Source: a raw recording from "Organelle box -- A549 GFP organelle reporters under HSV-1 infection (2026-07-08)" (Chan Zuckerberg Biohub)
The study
Live human A549 lung adenocarcinoma cells, each well carrying one GFP-tagged organelle marker, are left uninfected or given mCherry-tagged herpes simplex virus 1 (HSV-1) at MOI 3 and imaged on a spinning-disk confocal.

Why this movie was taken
It is one infected field of a collection pairing organelle reporters with label-free phase, virus and nuclear signals; this marker has 32 infected and 18 control fields. Nobody chose it for what it shows. Top left: GFP-TOMM20 (mitochondrial outer membrane), maximum projection that may not span the whole cell depth. Top right: phase reconstructed from brightfield, one plane. Bottom left: viral mCherry, which fills infected cells, one plane. Bottom right: Hoechst (DNA), one plane. Seven frames, at 0, 3, 6, 9, 12, 15 and 18 h after virus was added; 0.351 µm per pixel. Fluorescence is shown at gamma 0.7 with fixed contrast, and the brightest parts can saturate. Nothing corrects bleaching, drift or focus. Cells can move, divide or detach unseen between frames.

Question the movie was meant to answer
Over 18 h after virus is added, what, if anything, changes in the mitochondrial marker, cell shape, viral signal and nuclei, and when?

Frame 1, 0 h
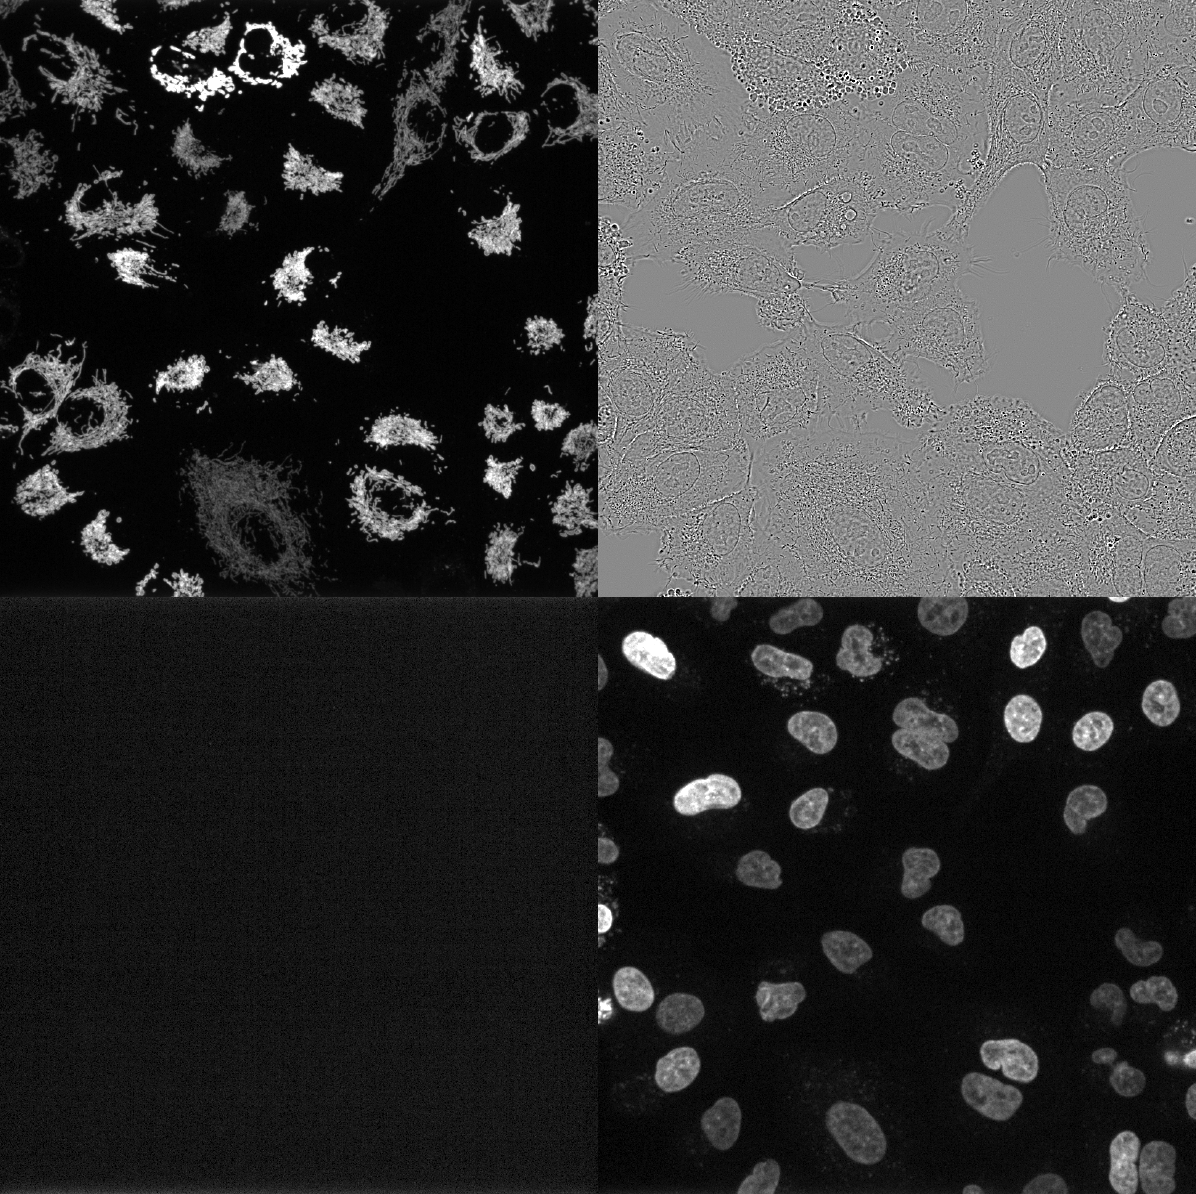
These A549 cells are a lung epithelial line, and HSV-1 will depend on their nuclei to transcribe and copy its DNA and on their cytoplasm to make its proteins. TOMM20 is a receptor of the outer-membrane import machinery, so the GFP outlines mitochondria, whose form reflects fusion, fission and transport along microtubules; it does not report membrane potential or respiration. The experiment asks how this network, cell shape and chromatin change as mCherry reports viral gene expression.

At 0 h no cell shows mCherry above background, as expected before viral protein has accumulated; particles may already be attached, but this signal cannot show them. The cells are flat and spread in a patchy monolayer with open gaps, and their nuclei are mostly oval or kidney-shaped with textured chromatin, some lobed or closely paired.

Mitochondria already vary: many cells hold them in a compact cluster on one side of the nucleus, others ring the nucleus, and one large, dim cell spreads fine filaments widely. Perinuclear clustering therefore cannot later be credited to virus by itself. Two neighbours have very bright, thick, clumped mitochondria, vesicle-filled cytoplasm and Hoechst-positive specks near their nuclei. They were probably stressed or strongly overexpressing the reporter beforehand, though saturation may exaggerate the thickness.

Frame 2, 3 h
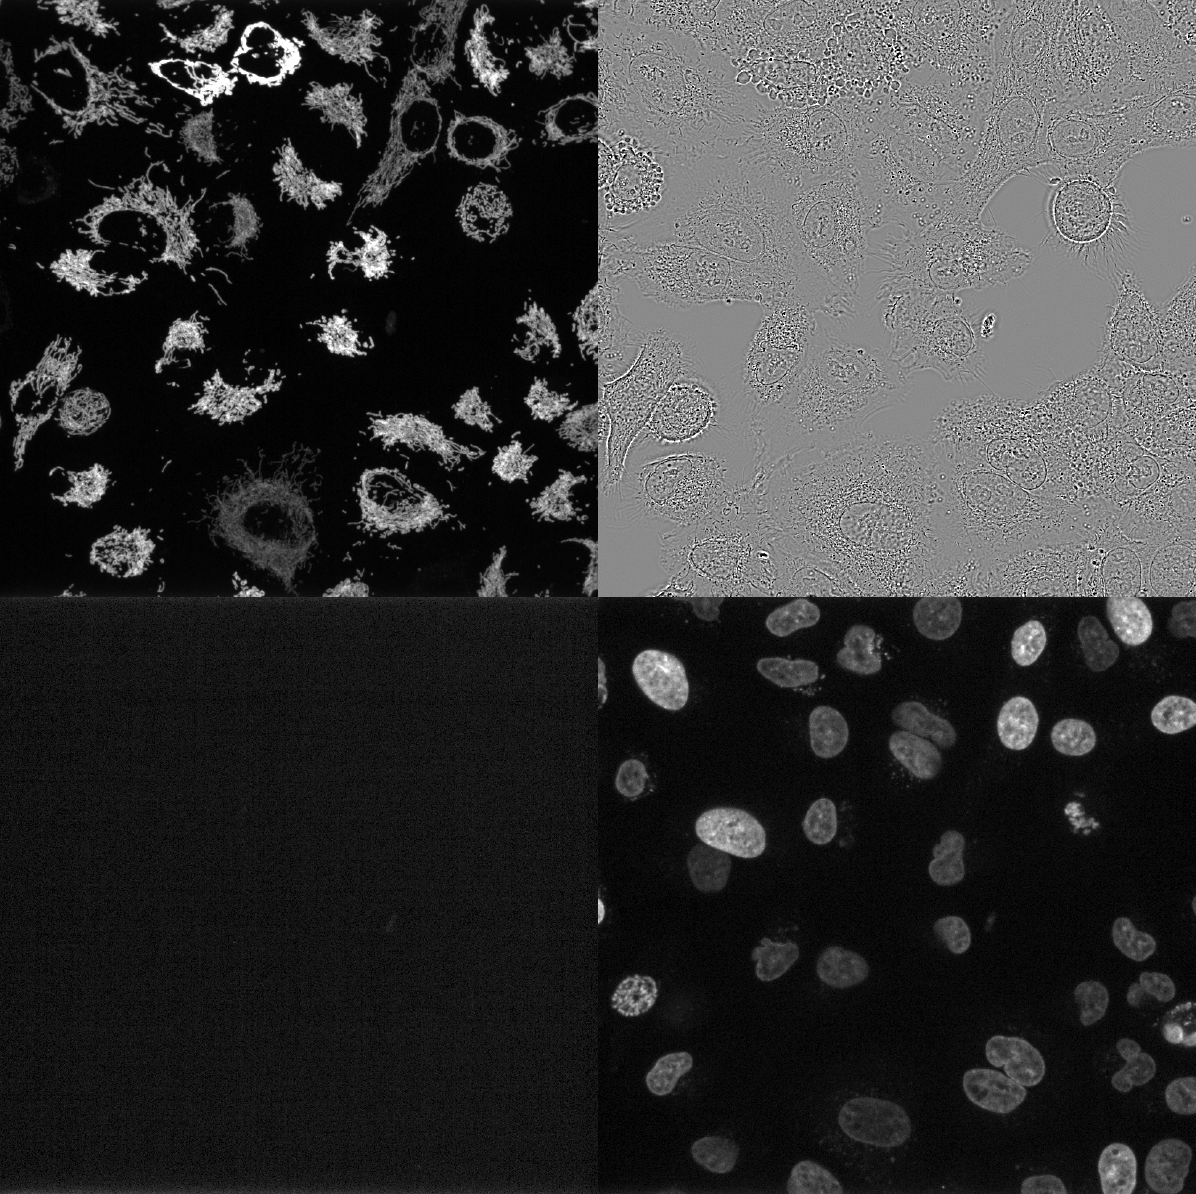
At 3 h the host cells are still running their own programme, including division. The cell bordering the largest gap has rounded, leaving retraction fibres on the dish, and its kidney-shaped nucleus has become an irregular cluster of condensed chromosomes; its mitochondria have dispersed into short pieces around them. This is probably prometaphase, when fission ordinarily helps share mitochondria between daughters, so this fragmentation need not be viral. Elsewhere an elongated cell has threadlike, condensed chromatin resembling prophase. Its rounded neighbour keeps filamentous mitochondria, but its DNA is nearly lost from the focal plane, leaving its stage unclear.

No cell shows mCherry; the faint speck also appears in the GFP and Hoechst panels at debris. HSV-1 usually expresses its earliest genes by now, so the reporter may lag or be below detection. In other work HSV-1 restrains the cell cycle; these cells may have been committed to mitosis already.

Interphase cells migrate and rearrange their mitochondria without a common shift toward fragmentation or clustering.

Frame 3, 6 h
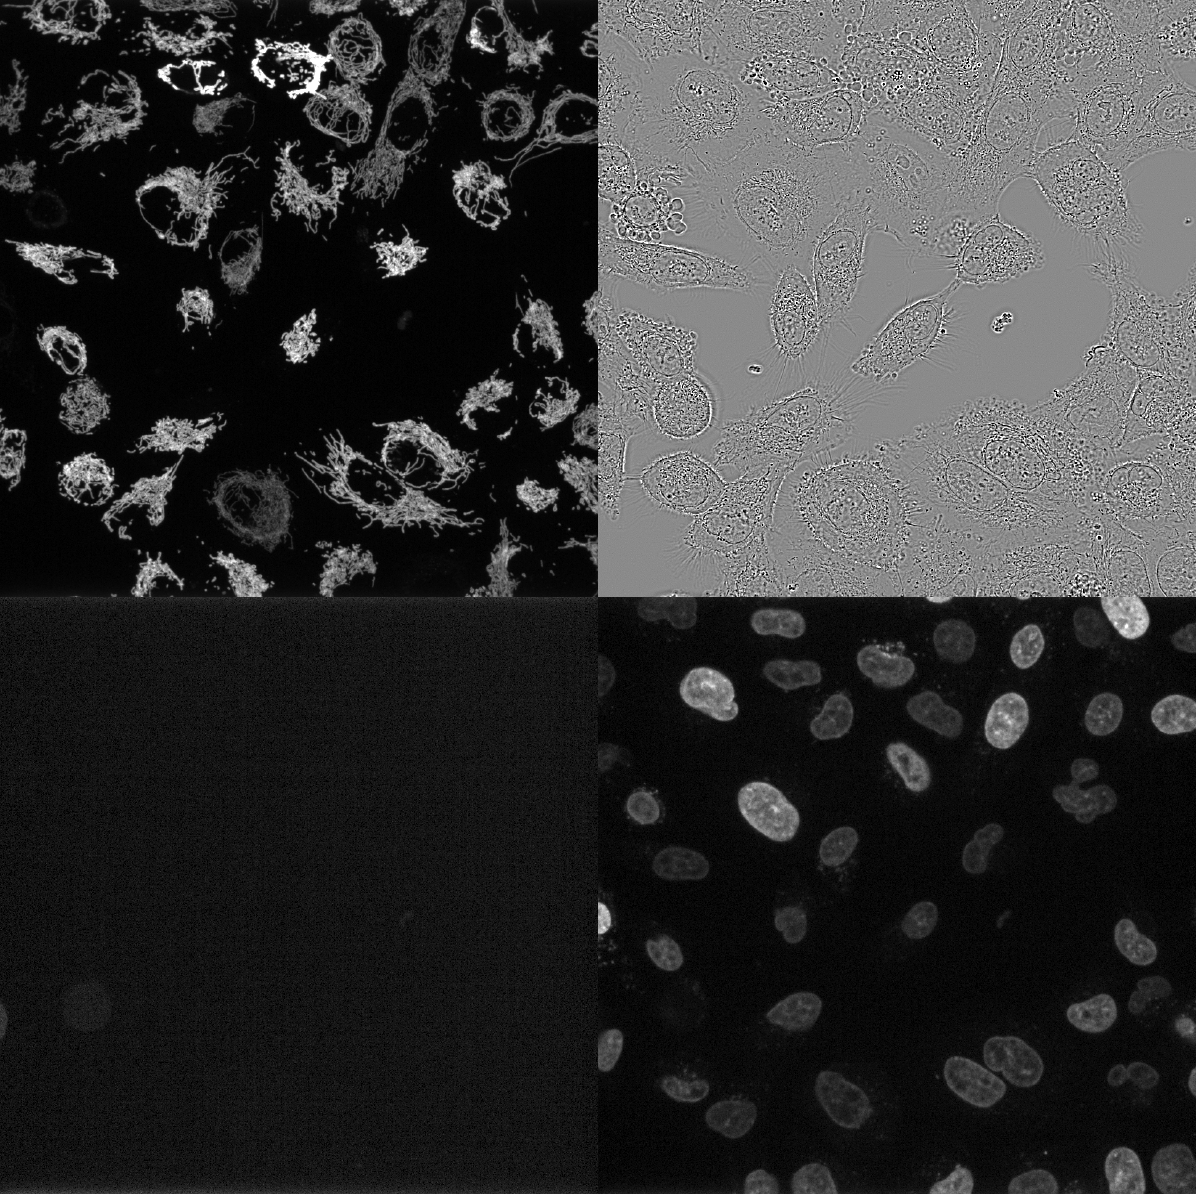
Viral protein has now become detectable, but in very few cells: weak mCherry fills the persistently rounded cell, and another cell cut by the field edge. The rounded cell's mitochondria remain a dense, curly network, so reporter onset has not brought obvious fragmentation. Staying round for 3 h could mean prolonged mitosis or infection-driven rounding; its DNA is still out of plane, so this frame cannot decide. Rounding also puts more cytoplasm into the imaged plane, so flat infected cells may be missed.

The mitotic cell at the large gap appears to have respread as one cell with a multilobed nucleus, suggesting faulty segregation or exit without division; its mitochondria have lengthened again, supporting mitotic rather than viral fragmentation.

Around the central gap, several mCherry-negative cells have narrowed, leaving retraction fibres as the gap widens. Uninfected control fields instead fill roughly half their gap area by this time, so early infection weakening adhesion is more likely than ordinary migration. Mitochondria have also lengthened before most cells show reporter: pieces per mitochondrial area are about 30% fewer than at 0 h, whereas controls show no fall. Gap-edge cells still keep compact clusters, and most nuclei retain textured chromatin.

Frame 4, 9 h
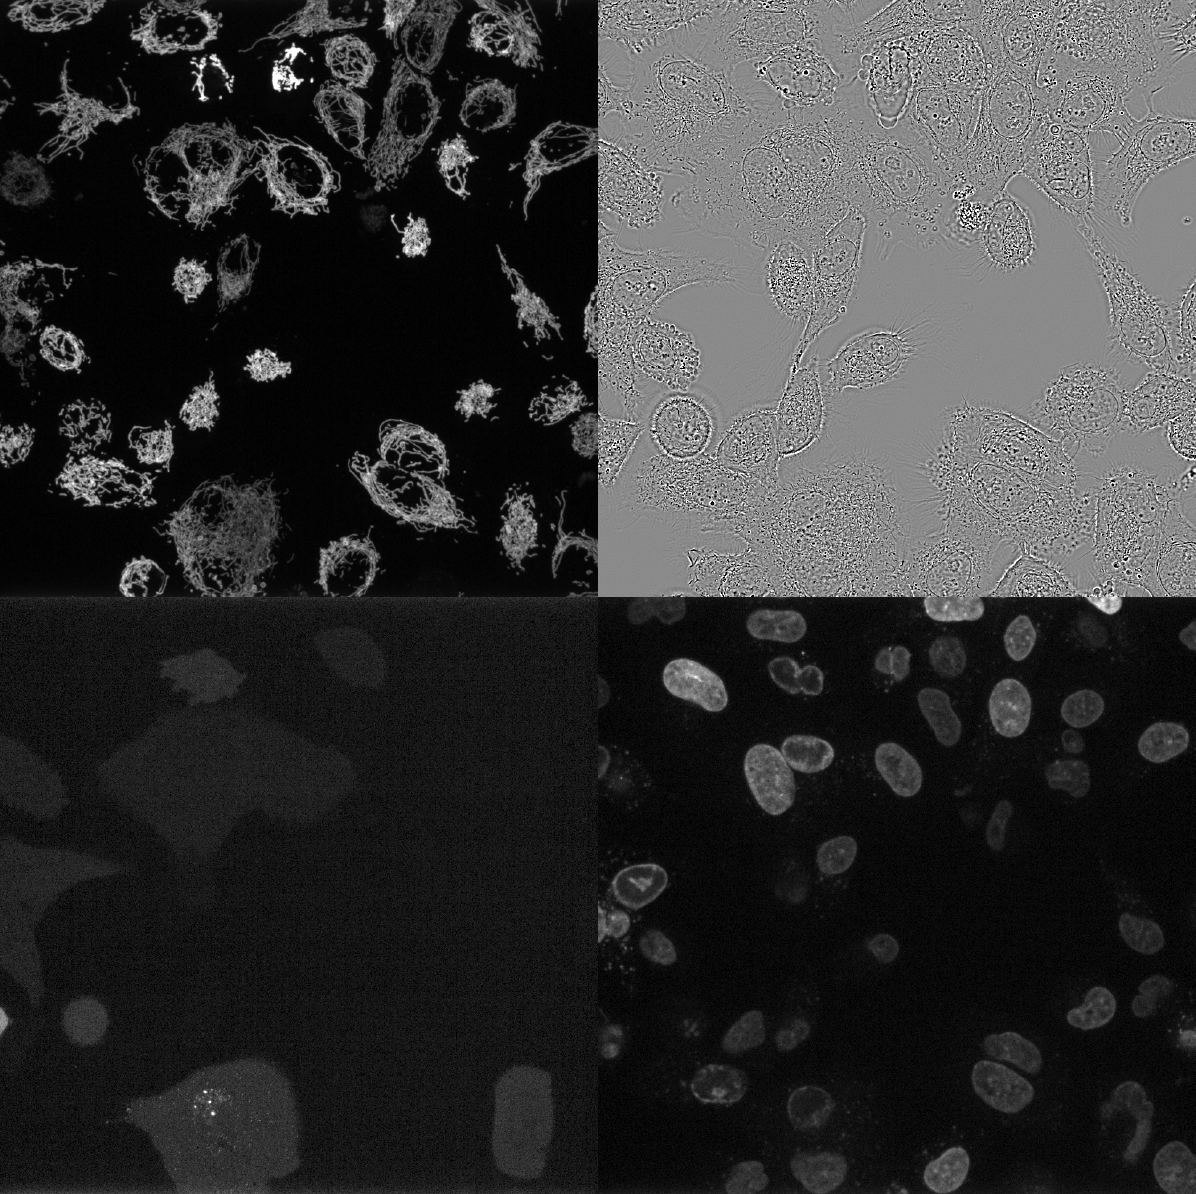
Viral gene expression has become widespread. About nine cell outlines now fill with mCherry, covering over a third of the nuclei, and the rounded cell first seen at 6 h has brightened. Onset is thus staggered by hours even at this MOI, as in other HSV-1 work [PMC5671993].

Several reporter-positive cells have changed nuclei: Hoechst now marks a rim around a paler interior, and one nucleus near the edge also keeps a bright central bar. In other work, chromatin moves to the rim as HSV-1 replication compartments grow [PMC6832731]; that probably applies here, though the compartments are unlabelled. A flat cell beside the rounded one has a similar rim without detectable mCherry, so remodelling does not require visible reporter.

The large, dim cell is positive, with bright mCherry bodies at its hollow nucleus, possibly viral protein assemblies. It spreads an extensive filament network, though its outline now holds a second nucleus and brighter mitochondria, perhaps a fused or overlapping neighbour. Filaments remain long in many cells, but the rounded cell's network has become sparse, short pieces, and the brightest cells' mitochondria have shrunk into clumps, perhaps partly from prior stress. Compact mitochondria persist in mCherry-negative gap cells.

Two nuclei now share one mitochondria-rich area. The same evenly bright mCherry patch also covers a third nucleus still ringed by its own mitochondria; fusion or overlap could explain this.

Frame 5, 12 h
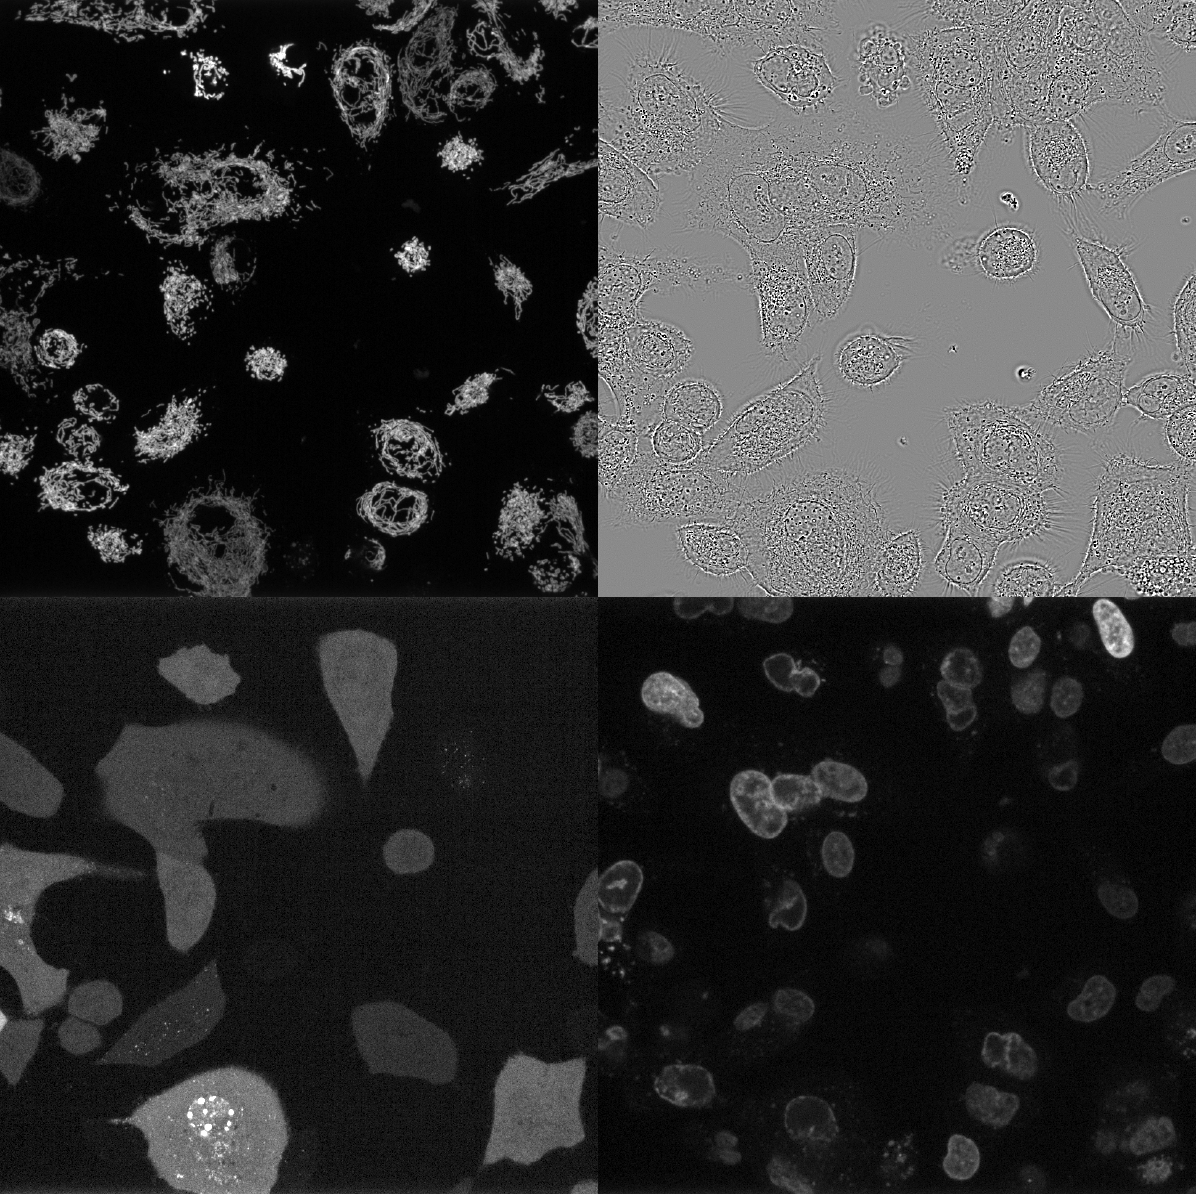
Infected cells are now probably fusing. The shared mCherry patch contains three nuclei, and the mitochondria that ringed the third nucleus separately at 9 h have joined the common mass, favouring fusion over overlap. Two other neighbouring pairs also appear to have merged, each as one reporter-filled outline with clustered nuclei. HSV-1 glycoproteins can drive such fusion.

mCherry has brightened and clearly fills about fifteen cell outlines, with several more barely detectable. Mitochondria have switched from lengthening to breaking up: pieces per mitochondrial area have risen by about 70% since 9 h, and the three-nucleus patch has gone from long filaments to short pieces. The pear-shaped cell keeps long filaments, so fragmentation is common, not obligatory. The large, dim cell has drawn its filaments around its hollow nucleus, where the bright mCherry bodies have grown larger and more numerous.

More cells have rounded, including one barely reporter-positive. One brightest-mitochondria cell is blebbing without mCherry, a sign of stress that need not end in death.

The persistently rounded cell now appears as two adjacent, equally mCherry-positive round cells that share out its mitochondria, so delayed mitosis probably explains its rounding and fragmentation, although its DNA was never clearly in plane.

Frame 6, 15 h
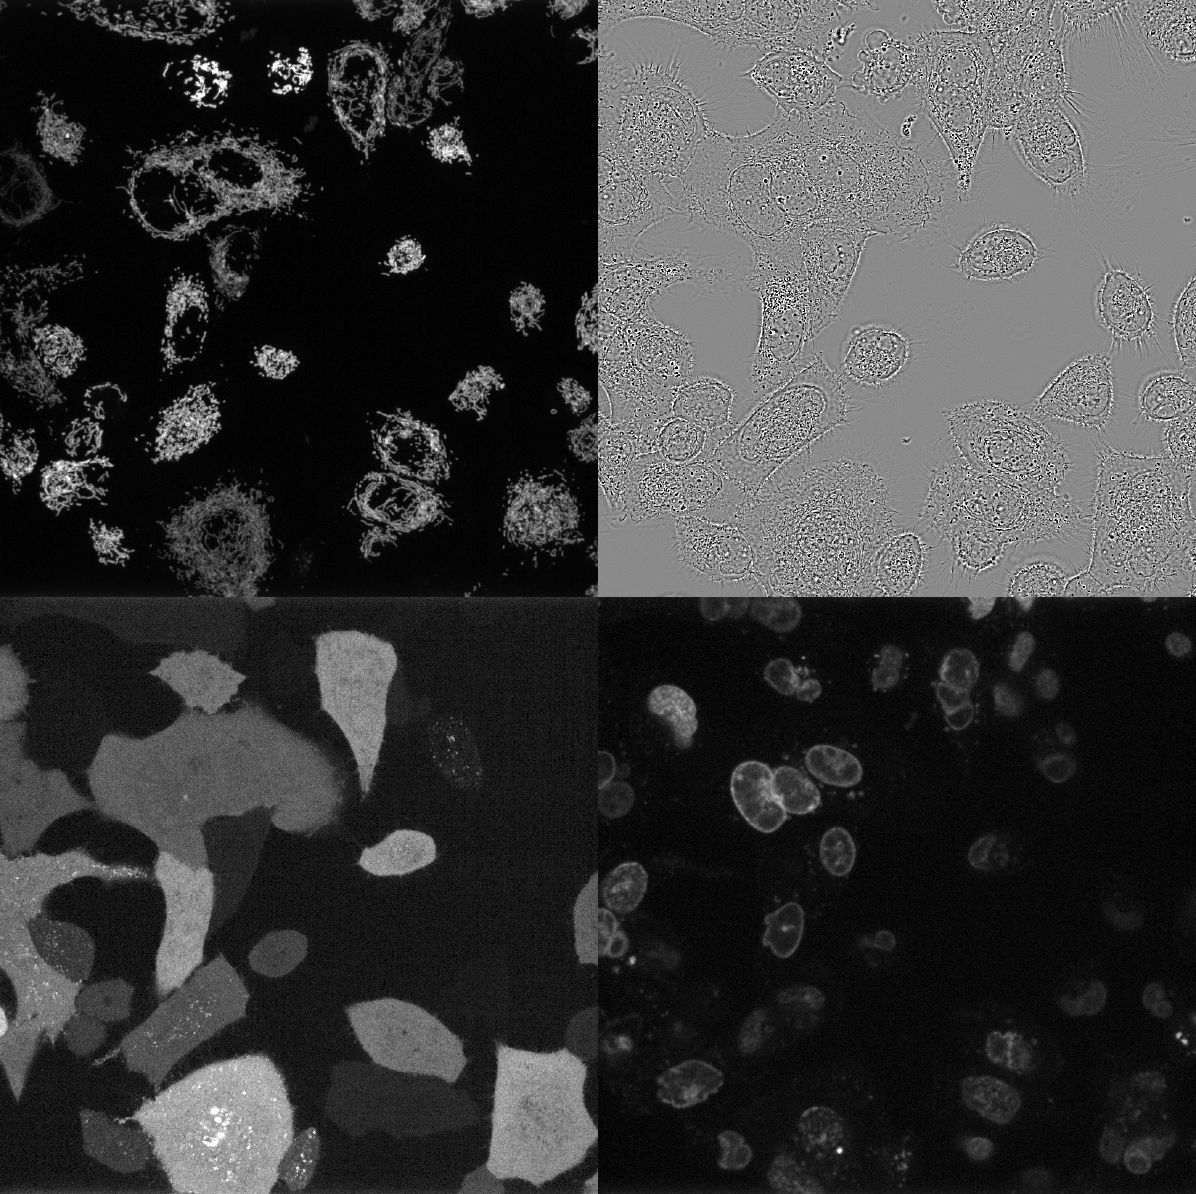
Infection is advancing at different rates from cell to cell. mCherry is now visible in nearly thirty cell outlines, and the pear-shaped cell and the rounded cell inside the gap have brightened strongly. The rounded cell has also elongated, so its rounding was reversible. The three-nucleus patch has brightened by less than twofold while its neighbour below has nearly tripled, and the two still meet at a sharp boundary, so those cytoplasms have probably not fused.

Nuclear remodelling can be well under way while the reporter is weak: the newly positive cell beside that patch already has chromatin gathered at its nuclear rim. More strikingly, the flat cell beside the two daughters keeps a rimmed nucleus with a bright inner body while its mCherry stays at background. The patch's nuclei also have clearer rims and paler interiors, consistent with expanding replication compartments.

Mitochondria remain mostly short pieces in the bright square cell and the punctate, elongated cell, while the large, dim cell keeps a network around its nucleus. mCherry puncta have increased in several cells, possibly viral assemblies or reporter aggregates.

The blebbing cell has partly respread, its mitochondria have dispersed, and its mCherry is at most barely above background, so blebbing was not a prompt death.

